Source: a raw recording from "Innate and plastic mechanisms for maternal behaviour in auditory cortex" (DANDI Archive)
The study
Mouse pups away from the nest emit ultrasonic distress calls. The authors co-house virgin females with a mother and litter, test pup retrieval every 12 hours, and image calcium in excitatory or inhibitory neurons of the auditory cortex while playing tones, pup calls, or calls made faster or slower.

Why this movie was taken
It is one of many recordings made before co-housing, at first retrieval and 24 h later, to compare responses across stages. This one is from mouse NV50 (C57BL/6 virgin female) at first retrieval. Calls morphed in tempo (changed interval between syllables) were played; sound times are not stored. The session name contains 61f, listed as a prototypical call. In vivo two-photon imaging of a calcium indicator (type not recorded) in excitatory neurons; a cell brightens as calcium rises with firing. One grey panel, about 3.9 frames per second, 59.14 s, from raw frames 520-753 of 2020. Each frame is a running mean of 3 (0.8 s), lightly smoothed, so brief events are blurred in time. Contrast is fixed; motion and bleaching are not corrected. No scale; the picture may be rotated or mirrored. The excerpt was not chosen for its content and may be uneventful.

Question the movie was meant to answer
Do excitatory neurons in the auditory cortex change their calcium signal while tempo-morphed pup calls are played at this stage, and which cells?

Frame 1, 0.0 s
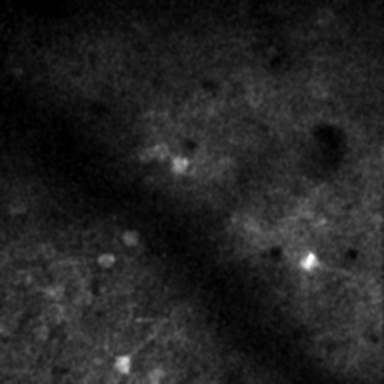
The auditory cortex of this virgin female contains excitatory neurons that carry a calcium indicator. When such a cell fires, calcium enters through voltage-gated channels and the soma brightens, then dims over one to several seconds as calcium is cleared and the indicator releases it. These cells receive thalamic and local cortical input, and local inhibition normally keeps their firing sparse; in awake rat auditory cortex, sounds drive strong firing in fewer than 5% of neurons at any instant (PMC2214813). Morphed pup calls vary the interval between syllables, so the experiment asks which cells follow the natural tempo and which tolerate faster or slower versions, at the point when she first retrieves pups.

At this moment a few somata stand out from a dim, diffuse neuropil of dendrites and axons. The brightest, beside the broad dark band, and another across that band both extend thin processes, probably dendrites. A third, less bright soma lies on the first cell's side, and two small round somata, here called the round bodies, sit near the band's opposite edge. The band is probably the shadow of a surface vessel, and the small dark spots could be vessels in cross-section or unlabelled cells.

One frame cannot separate recent firing from high resting calcium or heavy indicator expression. Most neurons, if labelled, are near baseline.

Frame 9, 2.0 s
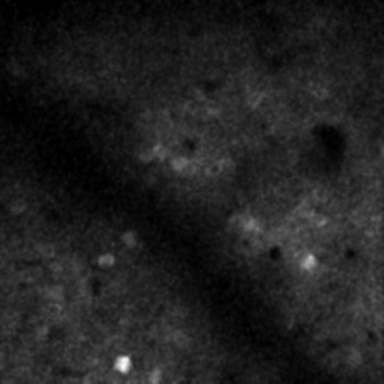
Three neurons are out of step. The soma across the dark band, on the round bodies' side, takes on calcium within the first second: it rises by 0.3 s, is brightest around 0.8-1.0 s, and has begun to fall by 2.0 s while still above its starting level. This fits a burst of spikes followed by slower clearance. Its dendrites show clearly early, then fade while the soma stays bright, perhaps because thin processes clear calcium faster, though a slight focus shift could also hide them.

Meanwhile the first bright cell loses about half its signal and its process, and the weaker soma on its side sinks almost to neuropil level. Both were probably recovering from firing near or before the excerpt's start, so their initial brightness was not just expression. Opposite changes argue against bleaching. The two round bodies dim only slightly, which could be slow recovery or a nearly steady resting signal. Without sound times, none of this can be tied to a call.

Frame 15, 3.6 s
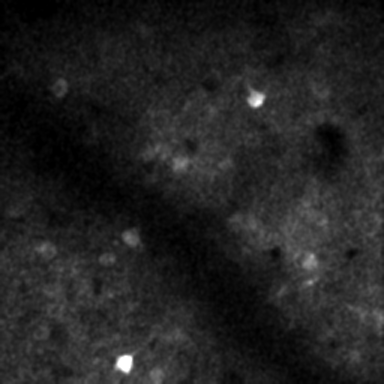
Several neurons begin to fire within about a second of each other. From 2.8 s a soma well away from the dark band climbs from neuropil level with its dendrite and peaks near 3.3 s, and over the same step the bright neuron on the round bodies' side regains signal and a visible dendrite, which fades again by 3.6 s. A fainter soma on that side also rises, the round body nearest the band starts to brighten by 3.3 s, and a ring-like soma at the far end of the band (cytoplasmic indicator around a dark nucleus) is first clear at 3.6 s. Calcium entry that fills soma and dendrite together fits bursts of spikes, and onsets this close suggest shared input, perhaps a call, though chance remains possible.

The population does not move as one: the other round body dims, and the first bright cell keeps losing calcium. The tissue also slides sideways slightly and the large vessel's outline changes a little, so a small depth shift may alter the faintest somata. It would hardly lift one soma about tenfold while its neighbours keep their level, so firing is the better reading for the two brightest cells.

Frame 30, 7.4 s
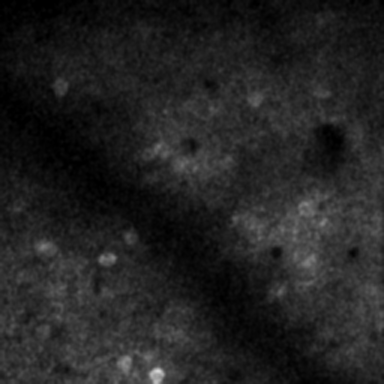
The two neurons that were brightest at 3.6 s, one on each side of the dark band, are clearing calcium after firing. Both dim step by step, steeply until about 5.6-6 s and then more slowly, while the vessel and small dark gaps keep their places. A focus shift would not easily give two such gradual decays. The first takes about two seconds to lose most of its signal, as expected when pumps and the indicator, not spikes, set the pace.

Other neurons follow their own timing. The round body nearest the band and the ring-like soma across the field both peak near 4.1 s; the ring-like one nearly vanishes by 6.7 s while the round body clears more slowly. A soma beside the decaying cell on the round bodies' side rises by 4.1 s, peaks near 5.1 s, sinks by 6.7 s and is bright again at 7.4 s, suggesting two separate bursts.

At 7.4 s several somata rise together, including a new ring-like one, along with nearby neuropil. Shared input, perhaps a call, could recruit them. One round body dims as its neighbour brightens, and the small gaps sharpen slightly, so a depth change may contribute to the faintest changes.

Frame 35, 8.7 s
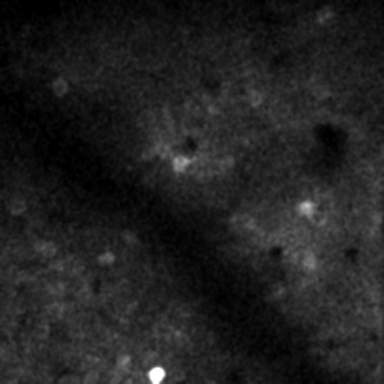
Excitatory neurons fire in a staggered sequence rather than as one group. A soma at the edge of the field, on the round bodies' side of the band, jumps by 7.7 s and stays at the display ceiling, so its peak and any decay are hidden. Across the band, the ring-like soma that was faint at 7.4 s fills with calcium by 7.7 s, peaks near 7.9-8.2 s and begins to dim. Thin dendrites light up near both cells, then fade while the somata stay bright. Spikes spreading back into dendrites would do this, since thin processes load and clear calcium fast; this supports my 2.0 s idea.

A third soma, beside a small dark gap, rises only from about 8.2 s and is still climbing at 8.7 s, so it was probably recruited later.

Neuropil and several other somata dim, including both round bodies. Input may be waning, but small gaps blur slightly, so a depth drift could contribute. It would not easily produce these separate onsets. Whether successive syllables drove them is unknown.

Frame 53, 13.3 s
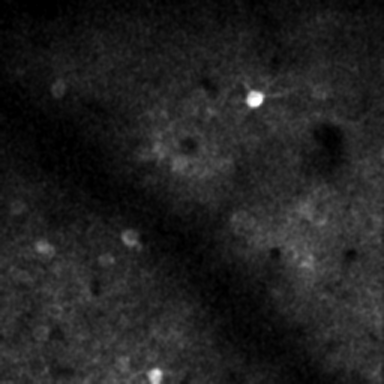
The population relaxes after its staggered firing, then several excitatory neurons fire close together, one of them strongly. The soma beside the small dark gap and the ring-like soma farther along that side of the band both lose calcium, reaching little above neuropil by 11.0-11.8 s. The edge cell's saturated area shrinks from about 8.5 s and is almost gone by 10.2 s, but it regrows near 11.2 s before the soma leaves the display ceiling at about 12 s. It then rises again at 13.3 s, so further bursts, not just a large first calcium load, prolong its recovery.

The soma that fired near 3 s, well away from the band, rises modestly between 9 and 11.5 s, wanes by 12.5 s, then reaches the ceiling with several dendrites lit by 13.3 s. Back-propagating spikes fit this, and its weak earlier rises could be a few spikes.

Across the band, one soma gains calcium from 11.8 s, and the round body nearest the band brightens sharply by 13.3 s with a darker nucleus, so it is a responsive neuron. The gaps hold their places, so movement hardly explains these onsets. Shared input is possible, but a link to a call remains unknown.

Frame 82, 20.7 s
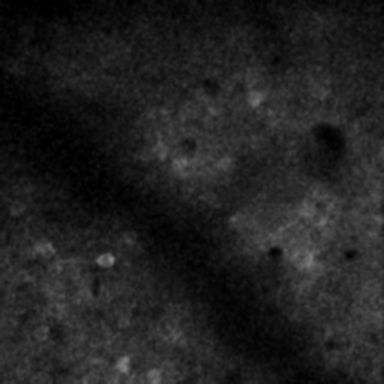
Excitatory neurons keep firing one after another, each probably in a short burst followed by slower calcium clearance. The neuron that burst at 13.3 s leaves the ceiling by 14.6 s, its dendrites already faded, and sinks toward neuropil by 19.5 s. As it recovers, the cell that was brightest at the start, between two small gaps, flares again at 15.1-15.6 s with a long dendrite, which is gone by 16.9 s. A faint soma far across the field, beyond the band's quiet end, also brightens near 16 s. The edge cell's neighbour, which was active in the first seconds, then reaches the ceiling by 16.6-16.9 s and decays through 20.7 s with a small rise near 19.7 s, while the edge cell clears its remaining calcium. Several neurons therefore fire repeatedly.

The round body nearest the band fades mostly after 15.9 s. By 20.7 s the second round body brightens with a ring-like outline and thin process, so its calcium also varies with probable firing.

The main gaps hold their places, so depth drift hardly explains these separate transients, although fainter somata seen only around 19.5 s are less certain. Neuropil shows no matching surge, arguing against one strong shared volley; call selectivity remains untestable.

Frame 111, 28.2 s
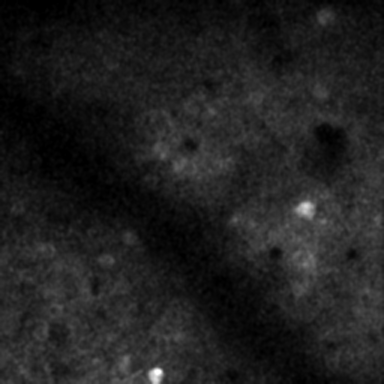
After about four quiet seconds, several excitatory neurons become active close together, probably through brief bursts. The second round body first peaks near 21.3 s and then clears calcium, and the edge cell's neighbour finishes recovering. The round body nearest the band rises modestly at 23.3-24.6 s and then fades.

Between 25.6 and 26.9 s, a soma between the small gap and the large vessel jumps to the display ceiling, with short dendrites spreading from it at 26.3 s. It occupies the place of the ring-like soma that fired near 8 s, not of the cell that burst at 13.3 s, so this is probably its second burst. A patch beyond the small gap and a soma near a far corner also brighten. By 28.2 s these last two have dimmed much more than the first, suggesting fewer spikes or faster clearance. The edge cell, after a smaller rise near 24.6 s, then flares with a thin process, so it joins later.

The gaps hold their places and neuropil barely changes, favouring sparse firing over a depth shift. Shared input, perhaps a call, could recruit these scattered cells, but coincidence remains possible.

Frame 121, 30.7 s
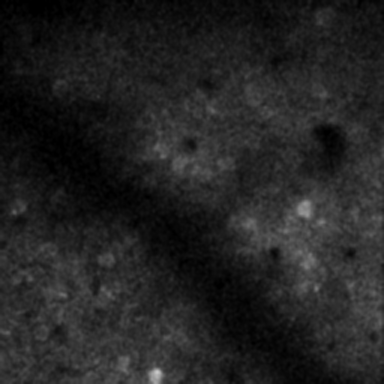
The two neurons that fired most strongly, the one between the small gap and the large vessel and the edge cell across the band, are clearing calcium without an evident second burst. Both dim step by step yet stay well above neuropil at 30.7 s. The edge cell's thin process is lost early while its soma stays bright, again fitting faster clearance in thin processes. The far-corner soma falls almost to background, so its response was probably weaker.

The second round body is the clearest new candidate for firing: it brightens modestly around 29.4-30.0 s, then fades by 30.7 s.

Other late changes are less certain. At 30.7 s a soma near the band and another at the far edge look brighter, but the large vessel's outline lengthens, a dim patch appears beyond the small gaps, and the round body nearest the band is lost. A depth shift could explain these together, so I would not count them as new recruitment. Without sound times, no call can be assigned.

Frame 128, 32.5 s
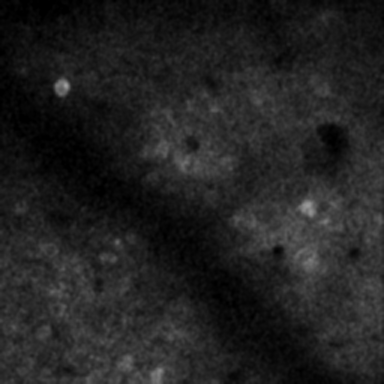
One excitatory neuron probably fires a fresh burst while the edge cell keeps clearing calcium. Beside the far end of the dark band, on the large vessel's side, the ring-like soma that fired near 4 s starts to gain signal by 31.4-31.7 s and climbs to clear brightness by 32.5 s, with no obvious decay yet. Its neighbours and neuropil show no matching surge, so this looks like sparse recruitment rather than a shared volley.

The brain also moves between 31.2 and 31.7 s: the gaps shift together and stay displaced, the dim patch beyond the small gaps disappears, and a ring-like soma sharpens beside the small gap. The somata near the band and at the far edge that looked brighter at 30.7 s fade, and both round bodies stay close to background, supporting a depth change over recruitment. The new soma keeps brightening after the gaps have largely settled, which favours calcium entry.

The edge cell dims to about half, perhaps partly through that shift. The neuron between the small gap and the large vessel barely changes, which could mean a few further spikes or simply slow clearance.

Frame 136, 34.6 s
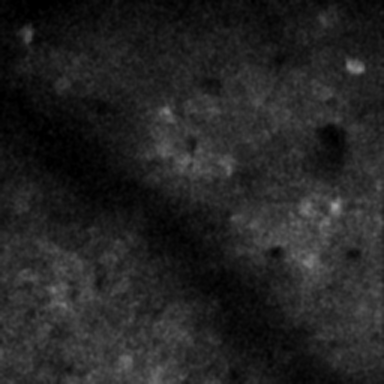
The imaged plane is probably sliding to a different depth, so cells that appear now may be newly in view and not all newly active. Between 32.8 and 34.6 s a compact soma emerges beside the neuron between the small gap and the large vessel, followed by somata at a near corner of the field, beside the small gap and beyond the large vessel. Over the same seconds both round bodies are barely above background, and the gaps blur and change shape. One local burst would not do all this.

Firing probably continues within the new plane. The compact soma peaks near 33.8 s and loses about a third of its signal by 34.6 s, and the soma beyond the vessel is still brightening steadily. The older responder next to the compact soma sinks but stays above neuropil. Neighbours this far out of step could have separate input or thresholds, but the depth change weakens that comparison.

The ring-like soma beside the far end of the band falls to about half within a second and then more gradually. Its decline resembles its own earlier transient near 4 s, so a burst followed by clearance remains the best reading. No call can be assigned.

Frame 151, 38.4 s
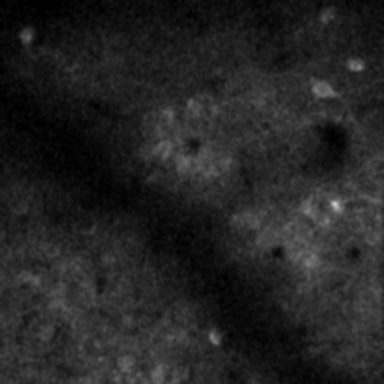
Several excitatory neurons are active at different times in the shifted plane, and the compact soma between the small gap and the large vessel probably keeps firing. It dips at 35.3 s, recovers by 36.4 s and stays bright to 38.4 s, when a thin process appears beside it. That is too prolonged for one brief burst, although the dip may be movement, since the vessel's outline changes then.

The soma beyond the large vessel peaks near 35.6 s, then dims stepwise to 37.9 s, which favours firing and clearance over depth alone. A soma near the band on the vessel's side peaks at 37.1 s and fades, and another beyond the small gap makes a brief rise near 37.6 s. Across the band, a soma at its edge gains signal from 36.7 s and is brightest at 38.4 s. It lies well along the band from both round bodies, which remain near background, so it is a different neuron, and the new depth may have helped reveal it.

Between 37.9 and 38.4 s another soma next to the vessel emerges abruptly with a short process. A burst spreading into dendrites fits, but nearby fine processes and the soma beyond it sharpen too, so a depth change remains possible.

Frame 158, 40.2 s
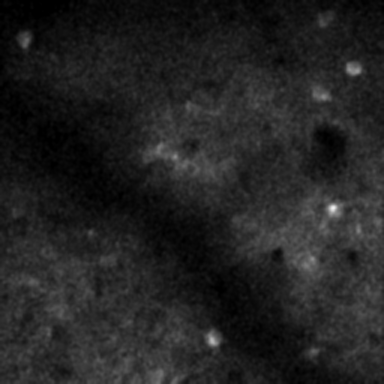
The excitatory neuron beside the large vessel probably did fire the burst I left uncertain at 38.4 s, and it is now clearing calcium. Its soma brightens further to 38.7-38.9 s, with a darker nucleus and a long dendrite curving past the vessel, as expected if spikes spread back into the dendrite. The dendrite is lost by 39.4 s, when the gaps shift together, so movement may hide it and cause part of the soma's drop. The soma then keeps dimming to 40.2 s with the gaps nearly still, which favours clearance.

Activity is not uniform: the compact soma below the vessel stays bright after its thin process fades, probably through continued spiking or high resting calcium. Across the band, the soma at its edge that began rising near 36.7 s brightens through 39.4-39.9 s and holds most of that signal. A faint soma at the opposite edge of the band emerges with the shift, and ring-like somata around the small gap blur, so depth movement may explain both. No call can be assigned.

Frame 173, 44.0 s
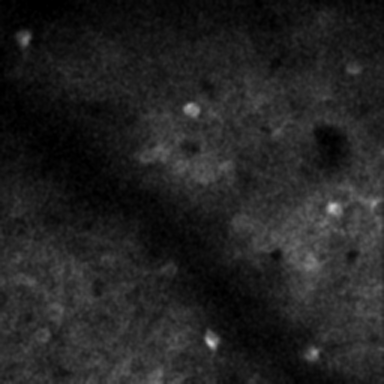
The neuron beside the large vessel finishes clearing calcium while several scattered excitatory neurons probably fire anew. Its soma fades stepwise and is nearly gone by 42.8 s, with the vessel and small gaps largely in place, which strengthens the burst-and-recovery reading.

A soma beyond the small gap gains signal weakly from 41.0 s, then brightens clearly between 42.8 and 43.5 s and stays bright to 44.0 s; a few spikes followed by a stronger burst would fit. Over the same step, the compact soma below the vessel recovers from a dip, and a long process at the field's edge near it lights up by 44.0 s, though they cannot be assigned to one cell. The faint soma at the band's edge also brightens, so calcium entry now seems more plausible there.

Shared input, perhaps a call, could drive this near-coincidence. The soma beyond the vessel, however, rises twice, near 40.3 and 42.5 s, and then dims steadily to 44.0 s, so it follows its own timing; a small depth change may add to its decline. The soma across the band that began rising near 36.7 s stays bright, suggesting sustained spiking or slow clearance.

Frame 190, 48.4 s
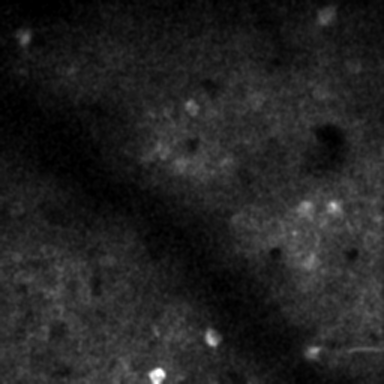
Several neurons fire close together at the end of this interval after recovering, which points to repeated short bursts rather than one sustained response. The edge cell gains calcium by 44.8 s, peaks near 45.3 s, fades until 47.6 s, then jumps to the display ceiling by 48.4 s. Within the same half second the neuron between the small gap and the large vessel lights up. It is the cell that burst near 26.6 s, and the compact soma beside it is already past its 47.6 s peak. The soma at the band's edge doubles its signal and a long thin process appears beside it; spikes spreading into a dendrite would fit, though the process may belong to another cell. Shared input, perhaps a call, could align these onsets.

Elsewhere, the far-corner soma rises from 46.1 to 47.6 s, while the soma beyond the vessel peaks near 46.3 s and fades. The soma beyond the small gap falls sharply by 44.8 s and rises more weakly near 47 s.

The other bright soma beside the band, across from the vessel, dips to 47.6 s and brightens again by 48.4 s. The gaps move only slightly then and neuropil shows no surge, so firing explains the abrupt onsets better than movement. Whether tempo-morphed calls drove it remains unknown.

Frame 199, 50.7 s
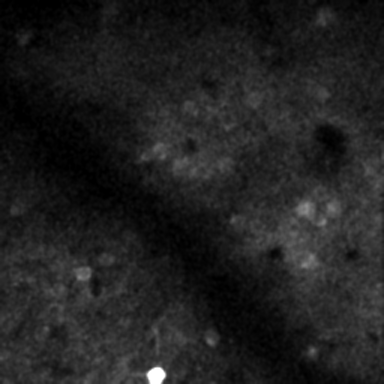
The edge cell probably keeps spiking while most other active neurons lose calcium. Its saturated area grows by 49.2 s and does not shrink by 50.7 s. Thin processes beside it light up around 49.2 s and remain visible, unlike the quickly lost process of its earlier burst. If they belong to this cell, continued spikes could be reloading its dendrites, although the display ceiling hides the soma's true time course.

Farther along that side of the band, a ring-like soma next to a narrow dark gap gains calcium from 48.6 s, peaks near 49.2 s, dips and is bright again by 50.5 s, so it probably fires more than once. Across the band, the compact soma's neighbour and a soma near a small gap also peak around 48.6-49.2 s and then wane slowly, while the compact soma itself declines.

The other bright soma at the band's edge on the edge cell's side loses most of its signal, and the far-corner soma fades. The long process near the band-edge soma across the band is lost by 49.2 s, before that soma finishes dimming. The tissue is also returning toward its earlier depth: somata that emerged after about 33 s fade together while fainter ring-like somata of the original plane regain definition. Those losses may therefore combine clearance with defocus.

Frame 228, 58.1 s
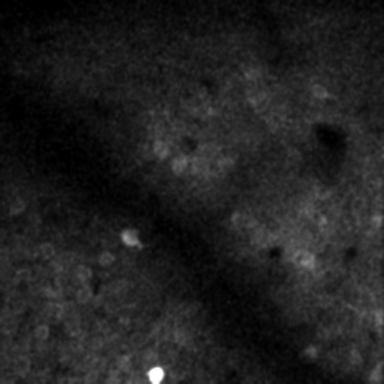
Two excitatory neurons probably fire in turn while most of the earlier responders recover. The soma at the band's edge flares by 55.6 s with a long process reaching the field's edge. The process is lost by 56.8 s while the soma is still bright, and the soma is faint by 58.1 s. The same pairing appeared at 48.4 s, so the process is now more likely this cell's own dendrite, loading and clearing calcium faster than the soma. Across the band, the round body nearest it, near background since about 31 s, then jumps to clear brightness between 57.1 and 58.1 s. Ring-like somata around it also sharpen, so a small depth change may contribute.

Between the small gap and the large vessel, the compact soma brightens briefly near 52.0 s while its neighbour goes on dimming, and both are low by 53.3-53.5 s. With the tissue back near its original depth, that difference suggests separate firing. The remaining bright soma beside the band and the soma by the narrow gap also clear.

The edge cell stays at the display ceiling for nearly ten seconds although its processes have faded. Its saturated area shrinks only partly and unevenly, so ongoing spikes or a very large calcium load could explain this, and my dendritic-reloading idea is weaker.

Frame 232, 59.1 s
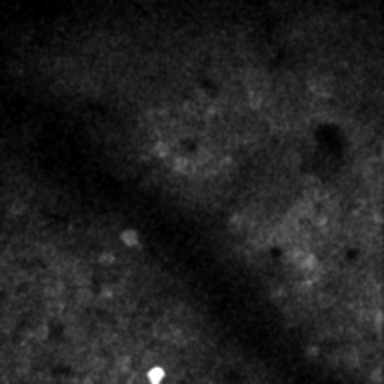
The neuron that rose last, the round body nearest the band, is probably beginning to clear calcium, but a depth shift makes its decay hard to read. Its soma holds to 58.4 s, drops by 58.6-58.9 s and then changes little, losing its short process by 59.1 s. Around the drop, neighbouring ring-like somata blur, the narrow gap softens, the soma beyond the large vessel fades and the small round gaps across the band sharpen. The active soma stays well above neuropil while its neighbours lose definition, which favours real firing at 58.1 s over focus alone. A small bright spot beside the narrow gap emerges during the shift, so I would not count it as recruitment.

The edge cell remains at the display ceiling, consistent with continued spiking or a large calcium load.

Over the minute, excitatory neurons probably fired sparsely, often singly but with several near-coincident groups of onsets, near 3, 26 and 48 s. Whether tempo-morphed calls drove them needs the missing sound times.

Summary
Excitatory auditory cortical neurons turn thalamic and local input into spikes. Spikes admit calcium, and the indicator reports this slowly, over seconds. Here a few scattered neurons brighten while most stay near a fairly steady neuropil, as expected where inhibition keeps firing sparse; in awake rat auditory cortex, sounds drive strong firing in fewer than 5% of neurons at any instant (PMC2214813).

Several neurons begin firing near 3 s and then decay. Others fire in sequence at 7.4-8.7 s, including the edge cell; a group follows near 13.3 s, then single cells at 15.6, 16.6 and 21.3 s. The neuron between the small gap and large vessel, which fired near 8 s, fires again at 26.6 s with a few others, and the edge cell follows at 28 s. A third group, again including these two cells, starts near 48.4 s. The edge cell then holds the display ceiling to the end.

From about 31 to 49 s the brain probably sits at a different depth. Both round bodies stay near background, and the compact soma, the one beyond the large vessel and one beside the band appear mainly in this period. Their later rises and falls suggest firing, but their first appearance and final loss may reflect focus.

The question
Partly. Individual excitatory neurons do change their calcium signal at first retrieval. The clearest are those that rise and decay while the tissue is nearly still: the neuron well away from the band (3.3 and 13.3 s), the neuron between the small gap and large vessel (8, 26.6 s), the first bright cell (15.6 s), the edge cell's neighbour (16.6 s), the edge cell (8 and 28 s) and both round bodies. Cells seen mainly between 31 and 49 s are weaker evidence. Whether calls or their tempo caused any change cannot be answered: without sound times, evoked and spontaneous firing look alike. One animal at one stage also cannot show an effect of experience.

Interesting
1. The edge cell responds repeatedly, and its last signal lasts over ten seconds, although after 27.6 and 45.3 s it left the ceiling within about a second. It may fire persistently or in repeated bursts; a very large calcium load, heavy expression or poor health could also contribute. Confidence is high for recurrence, low for cause. Unsaturated raw traces, targeted recording and later sessions would test it.

2. Onsets cluster near 3, 26 and 48 s, yet neighbours can differ: near 52 s the compact soma brightens while the cell beside it dims. Shared input to some cells and different tuning in others would fit, since neighbouring auditory cortical neurons often differ in frequency preference (PMC7269667). Confidence is low to moderate, because clustering could be spontaneous and few cells are involved. Motion-corrected traces aligned to repeated calls, compared with silence, would separate these.

3. Thin processes often fade before bright somata, most clearly beside the band-edge soma at 48.4 s and 55.6 s. Back-propagating spikes with faster dendritic clearance would fit. Confidence is low to moderate, because focus changes and uncertain ownership also fit. Fast volumetric imaging of sparsely labelled cells with a structural marker would test it.

